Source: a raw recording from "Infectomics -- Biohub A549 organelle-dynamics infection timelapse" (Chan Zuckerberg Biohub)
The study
Live A549 human lung adenocarcinoma cells carrying a fluorescent organelle reporter and a viral-infection sensor are filmed on Mantis, a combined label-free and light-sheet microscope, to follow organelles over time with and without flavivirus. With this marker, 8 uninfected fields and 8 dengue-infected fields (MOI 5) were filmed.

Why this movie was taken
It is one of the uninfected control fields (no virus or vehicle added), for comparison with the dengue wells. Top panel: fluorescence, green = SEC61B (endoplasmic reticulum), magenta = mCherry viral infection sensor. From general knowledge, not the record, such sensors are anchored in the ER and move into the nucleus once cut by the viral protease. Bottom panel: label-free phase of the same field, one plane. 125 frames, 10 min apart, from 4 h to 24.67 h after the plate's other wells were infected (taking the archive's time as that of the first frame); 0.189 µm per pixel. Fluorescence is a projection that may not span the whole cell depth, shown with gamma 0.7 and fixed contrast; the brightest parts can saturate. Bleaching, drift and focus are uncorrected. Fields of one well may overlap. The field was not chosen for what it shows and may be uneventful.

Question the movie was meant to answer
Without virus, how do the ER marker, the sensor's brightness and location, and the cells' shape, position and number behave over about 20 h?

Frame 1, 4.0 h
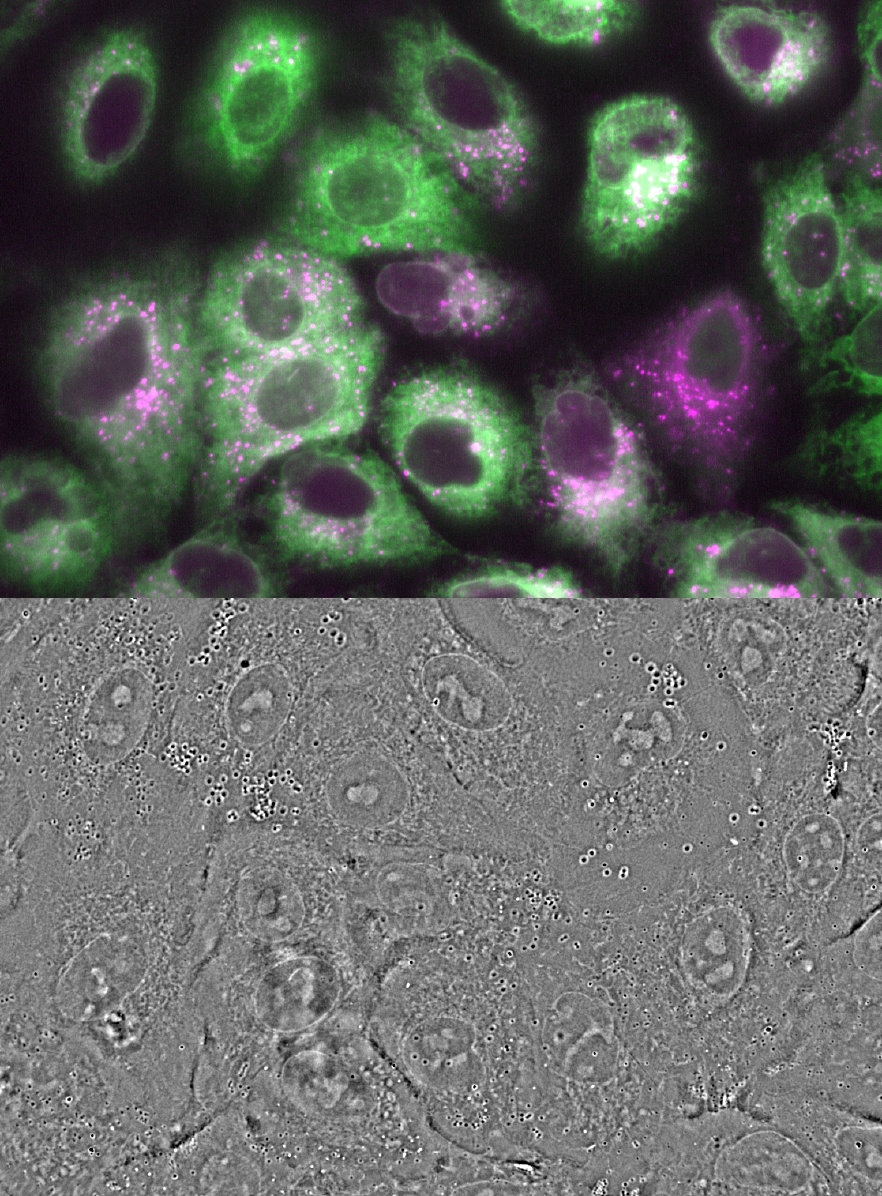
These A549 cells, from a lung adenocarcinoma, form a nearly continuous flat sheet: phase shows thin cytoplasm filling much of the space that looks empty in fluorescence. SEC61B, a subunit of the ER's protein-translocation channel, marks a network continuous with the nuclear envelope, so it rings the nuclei, is densest around them where the cells are thick, and thins into a mesh outward. Its brightness differs widely between neighbours, and one cell carries mostly sensor, probably reflecting uneven transgene expression.

In designs of this kind, the ER-anchored mCherry sensor is released to the nucleus when dengue protease cuts it. Without virus, this field tests how stable that readout and the ER are as cells move, divide or age.

At the start, the sensor sits mainly in bright cytoplasmic puncta, often clustered beside the nucleus. These are probably lysosomes, since mCherry resists acid and degradation, though aggregates are possible. Several nuclei, including two lobed ones, also hold a faint diffuse sensor signal; with no virus added, this is baseline, perhaps from free mCherry fragments or out-of-focus light. Nuclei are intact with prominent nucleoli, so most cells are in interphase, and none is clearly in mitosis or dying. Refractile granules in the cytoplasm are probably lipid droplets or other vesicles.

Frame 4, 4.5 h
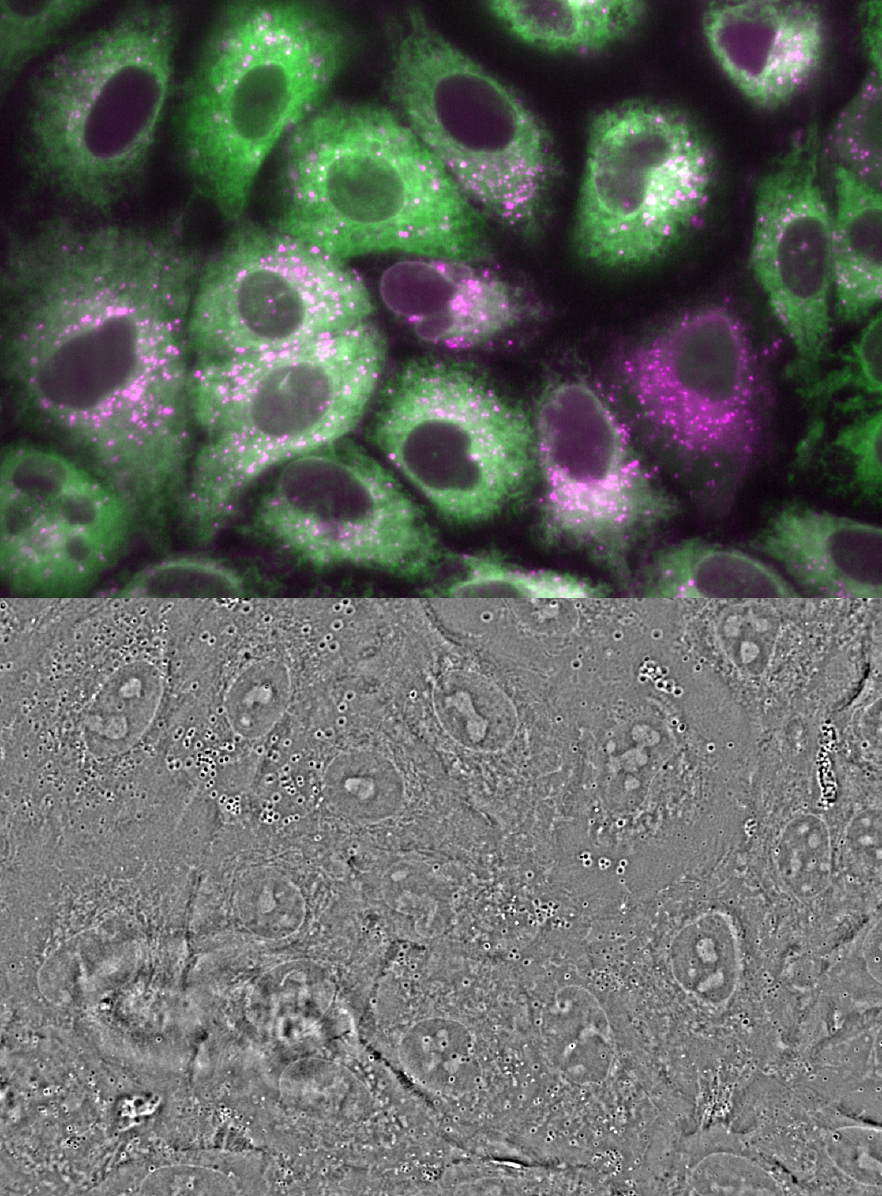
The cells carry on normal interphase housekeeping, mainly by moving organelles around. Sensor-bearing puncta change arrangement every 10 minutes but stay cytoplasmic, still crowding beside many nuclei. This fits lysosomes carried back and forth along microtubules better than fixed aggregates, though mobile aggregates remain possible. Phase granules regroup too, gathering into a column near the sheet's edge.

SEC61B becomes visible farther from the nucleus in several cells at once, especially those with little peripheral signal at first. ER extension or cell spreading could contribute, but the shared change, with nuclear-envelope folds fading, suggests that the imaged depth shifted.

One lobed nucleus becomes a smoother oval, perhaps through cytoskeletal remodelling or the same depth change. Nuclear sensor signal stays faint, with no new accumulation, so the baseline holds. In phase, a blurred disturbance extends leftward over neighbouring cells without matching damage to the ER beneath, probably an out-of-focus cell or debris above the sheet. No division or death is evident.

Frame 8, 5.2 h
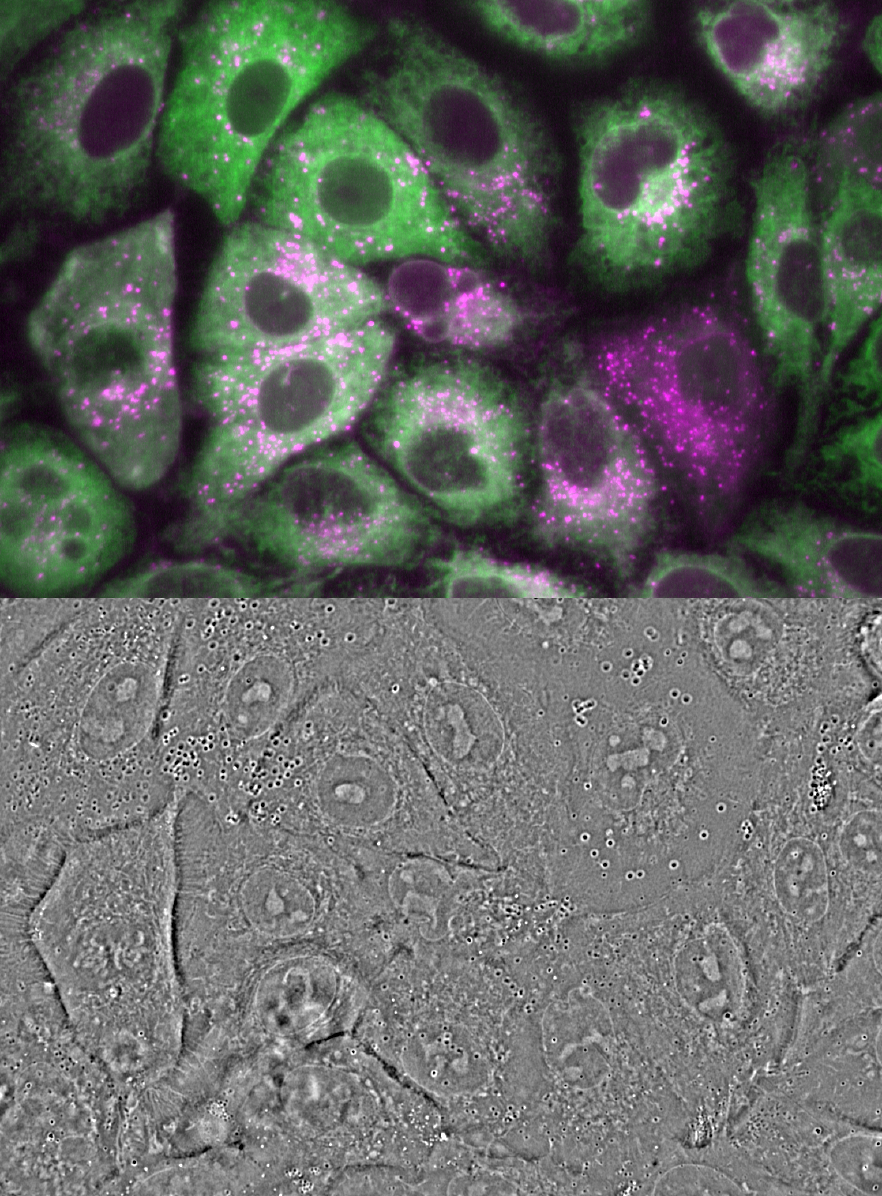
One cell at the left of the sheet has left interphase and is entering mitosis, at about prometaphase. Its nucleus is still sharply outlined at 5.0 h but has lost its faint sensor tint, suggesting that the envelope had become leaky and diffuse mCherry was escaping. By 5.2 h the SEC61B-free nuclear area is smaller and ragged, and phase shows thread-like, probably condensed chromosomes in place of nucleoli. Envelope breakdown would let ER membrane close in around them.

The cell also pulls in its wide margin between 5.0 and 5.2 h, becoming a compact polygon fringed with fine retraction fibres. In other cells, mitotic adhesion disassembly and actomyosin contraction drive such rounding, while the fibres preserve anchorage for respreading. Its sensor puncta spread around the former nucleus but remain discrete.

The loss of nuclear tint favours a soluble mCherry pool over out-of-focus light, at least in this cell. Other cells stay in interphase, without new nuclear sensor accumulation. The out-of-focus object has drifted off the mitotic cell, supporting its position above the sheet.

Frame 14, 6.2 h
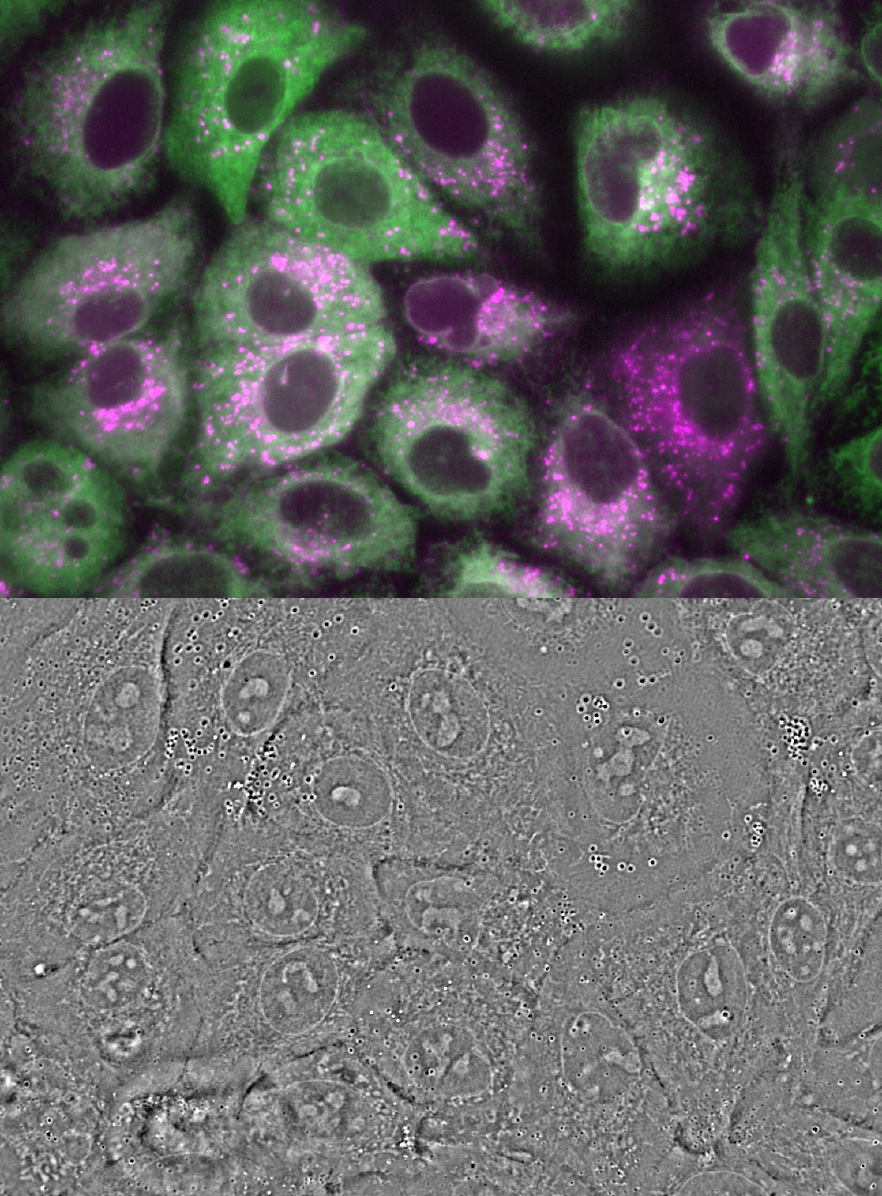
The left-hand mitotic cell has divided into two daughters that are already back in interphase. It is still single at 5.3 h, with a compact ER-free chromatin region. By 5.5 h a furrow separates two cells, each with a narrow SEC61B-free bar of chromatin facing its sister, so anaphase and most of the furrowing fit within about 10 minutes. The daughters respread by 5.7 h, probably reattaching along retraction fibres, and their nuclei then swell into ovals with visible nucleoli by 6.2 h.

Diffuse sensor signal returns to both nuclei from about 5.8 h. Together with its earlier loss, this suggests soluble mCherry re-entering through rebuilt envelopes and pores, so a nuclear tint can arise without virus. The puncta are shared between daughters and gather mostly on the side away from the sister, probably drawn along microtubules toward the centrosomes, which favours lysosomes.

Elsewhere, cells remain in interphase; clearer nuclear outlines in several probably reflect a change in imaged depth.

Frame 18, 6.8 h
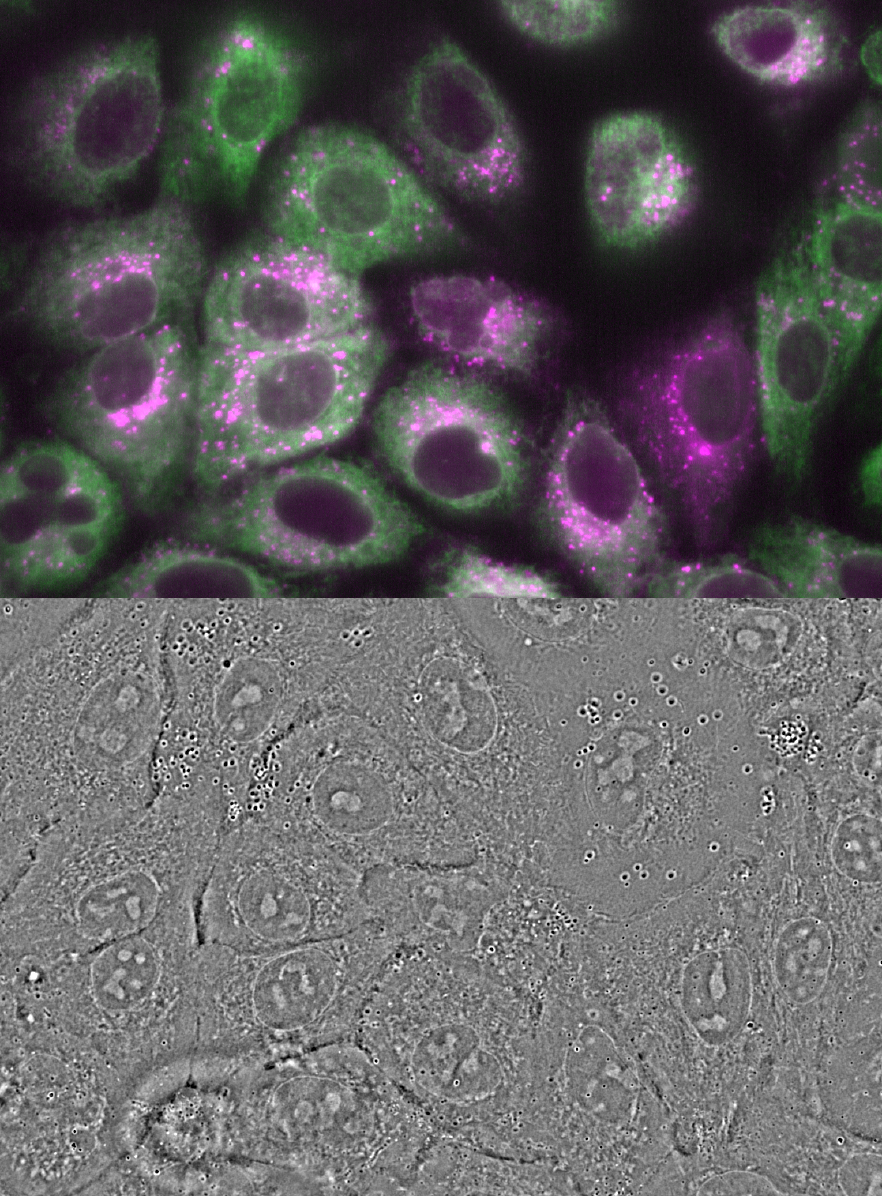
The two daughters are settling further into interphase. Their nuclei are smooth ovals, and their nucleoli have merged into fewer, larger bodies, most clearly in the lower daughter. In other human cells about ten nucleoli form after mitosis and later fuse (PMC6879204). Their sensor puncta still crowd on the side away from the sister, denser in the lower cell, so the polarity set at division has persisted.

In the cell dominated by sensor, scattered puncta draw toward one bright focus beside the nucleus by 6.8 h. This probably reflects dynein-driven transport of lysosomes toward the centrosome, though loss of peripheral puncta from the imaged depth may exaggerate it.

SEC61B margins recede in many cells together, and ER mesh appears over the large upper-right cell's nucleus, yet phase shows its wide cytoplasm still spread, so the imaged depth has probably moved up. SEC61B also dims overall, losing about a quarter of its signal since 6.2 h against about a tenth for the sensor. Other wells dim similarly around this time, so bleaching or falling reporter expression probably contributes, rather than ER loss in these cells. Nuclear sensor stays at baseline, and no new division or death is evident.

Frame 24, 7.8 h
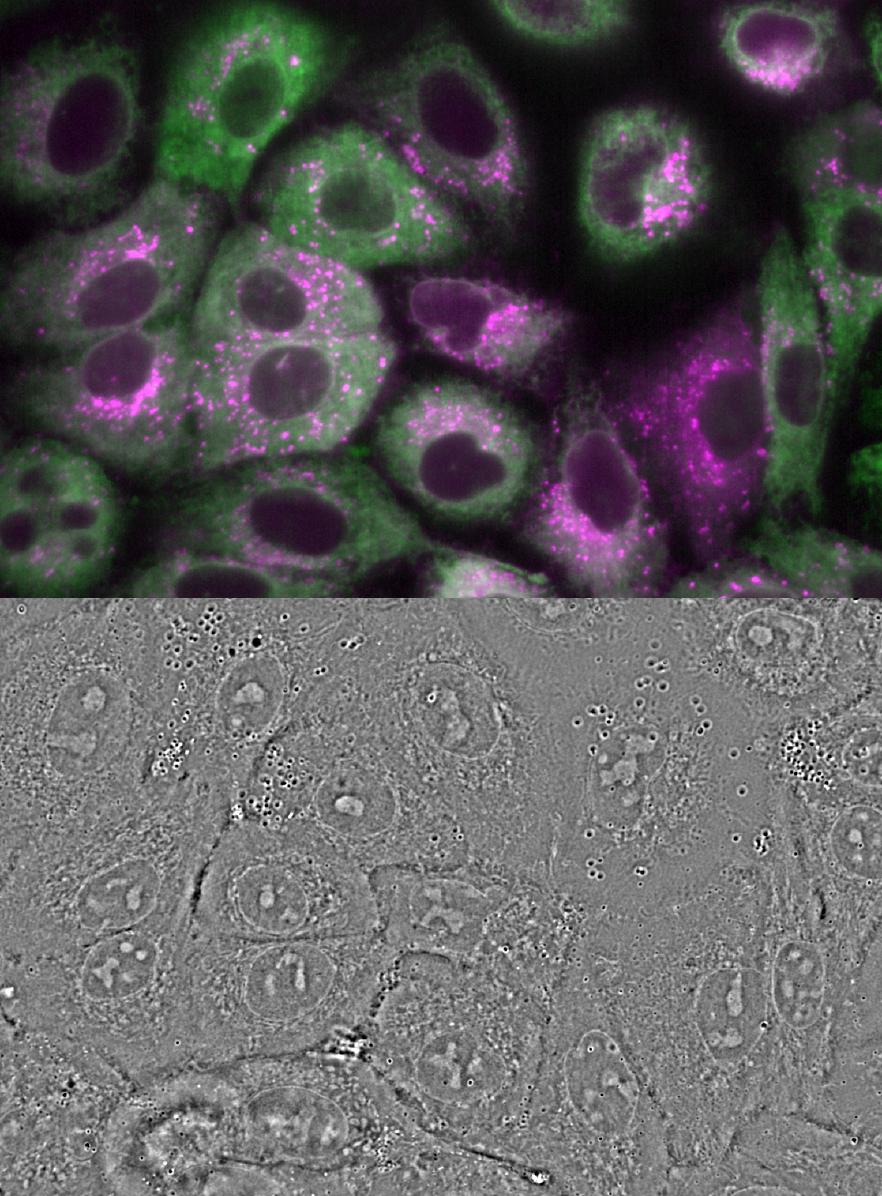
The sensor-dominated cell reverses its earlier inward transport: puncta that had gathered at one focus beside the nucleus scatter through a broader cytoplasm by 7.8 h, probably as kinesin-driven movement outweighs dynein. Its nucleus shifts about 5 µm and comes to lie against the neighbouring SEC61B-rich cell, which narrows into a spindle, suggesting that the two are moving past or pressing on each other. Puncta also disperse in the upper cell of the central pair, whereas the lower mitotic daughter keeps its crowded cluster, so division polarity has lasted over two hours.

A refractile clump moves over the sheet, mainly between 7.2 and 7.3 h, and by 7.8 h a small patch of SEC61B-channel signal travels with it. With no nucleus or ER network of its own, it is more likely a loose cell fragment than a living cell. The thin process nearby tapers from the elongated cell below the central pair, so it is probably that cell's own margin.

The large upper-right cell's nucleus is clearer of ER mesh again, supporting a reversible depth shift. Nuclear sensor stays at baseline, with no new division or death evident.

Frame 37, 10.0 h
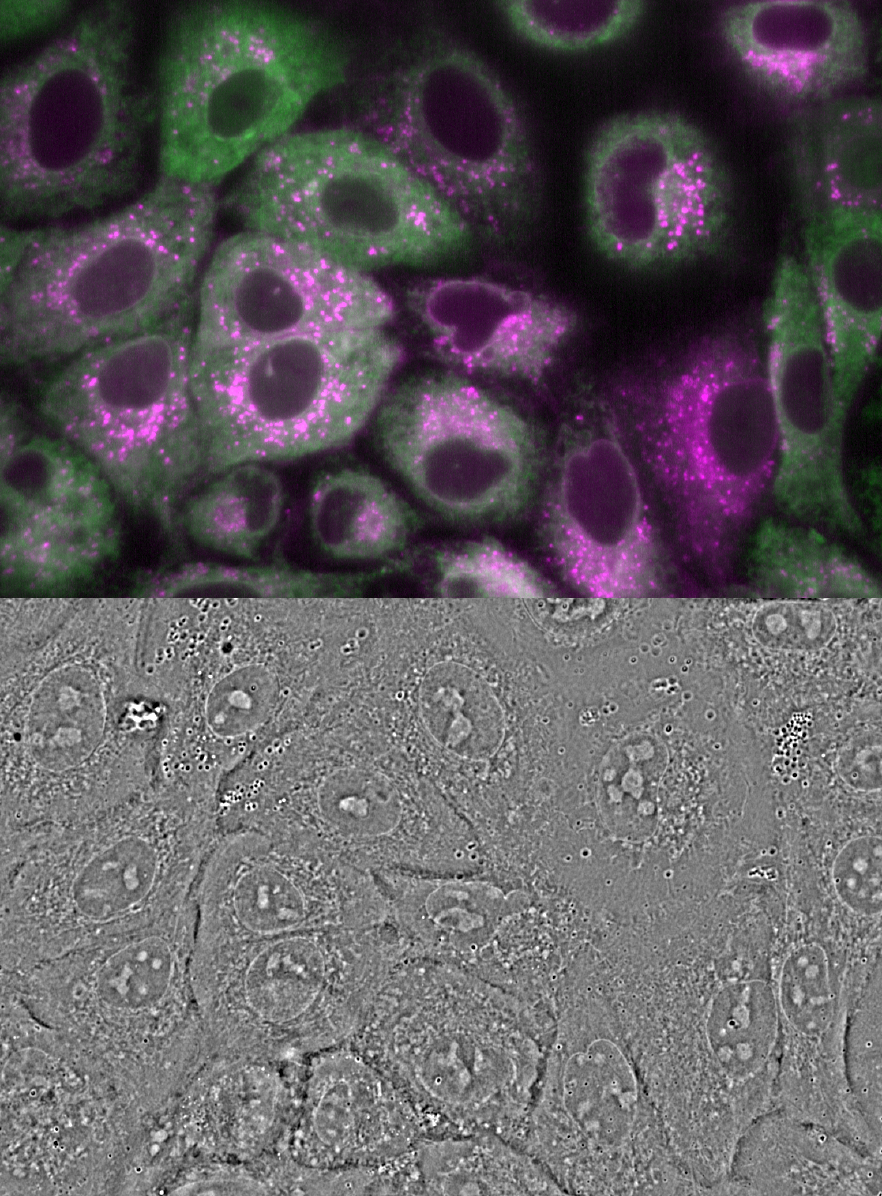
A second cell, the elongated one below the central pair, completes mitosis. It is still spread at 9.0 h, with a hazier nuclear outline that may mark prophase. By 9.2 h ER and puncta have invaded the nuclear area, so the envelope has opened. At 9.3 h the cell is round and fringed by retraction fibres, and SEC61B-labelled ER excludes an uneven bar of chromatin, probably a metaphase plate. Two blebbing daughters already lie side by side at 9.5 h, so anaphase and most of the furrowing again fit within about 10 minutes. The daughters are re-forming nuclei by 10.0 h, while still compact. Each again gathers its sensor puncta on the side away from its sister, strengthening the idea that spindle-pole microtubules collect them.

The first pair's polarity is now relaxing: the lower daughter's dense cluster loosens into separate puncta. In the central pair, puncta keep rearranging without a lasting change in size, so nothing here shows lysosome fusion or growth. No lasting nuclear sensor gain is evident, and the refractile clump continues to drift across other cells.

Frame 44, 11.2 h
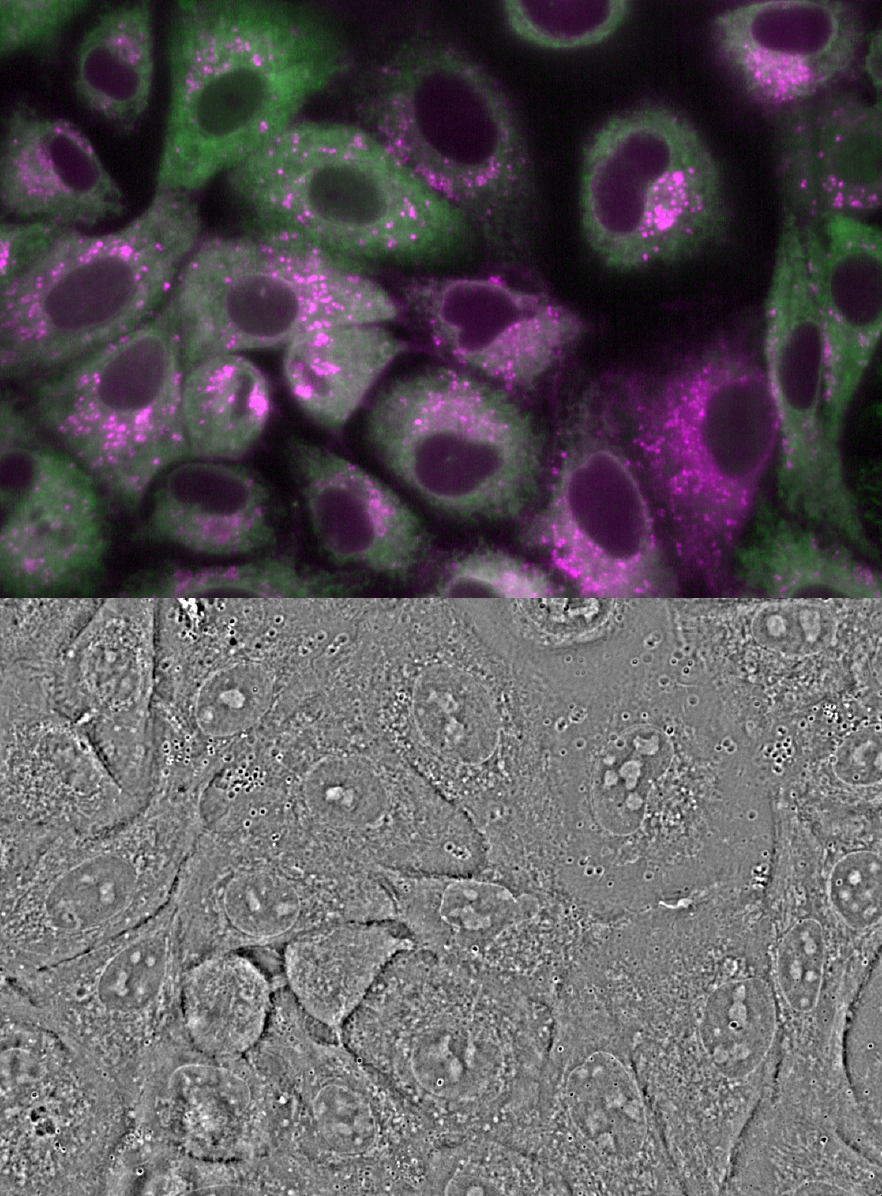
Two more cells divide, so the uninfected sheet keeps proliferating. In the upper-left cell, ER invades a ragged nuclear area at 10.3 h. By 10.7 h its chromosomes form two parallel bars within a furrowing cell, as in late anaphase. Its daughters separate by 10.8 h and are respreading around oval nuclei by 11.2 h.

The lower cell of the central pair follows. A fold in its nuclear envelope enlarges by 10.3 h, perhaps pulled inward by microtubules before breakdown. The nucleus has lost its outline and sensor tint by 10.7 h, chromatin narrows into a plate at 10.8 h, and two daughters appear by 11.0 h. The upper partner stays in interphase, so the pair are separate cells.

The upper-left daughters carry their puncta away from each other, but the central ones hold large clusters partly facing the sister, so the polarity I described is not universal. The 10.0 h daughters spread and their nuclei enlarge. Interphase nuclear sensor stays at baseline.

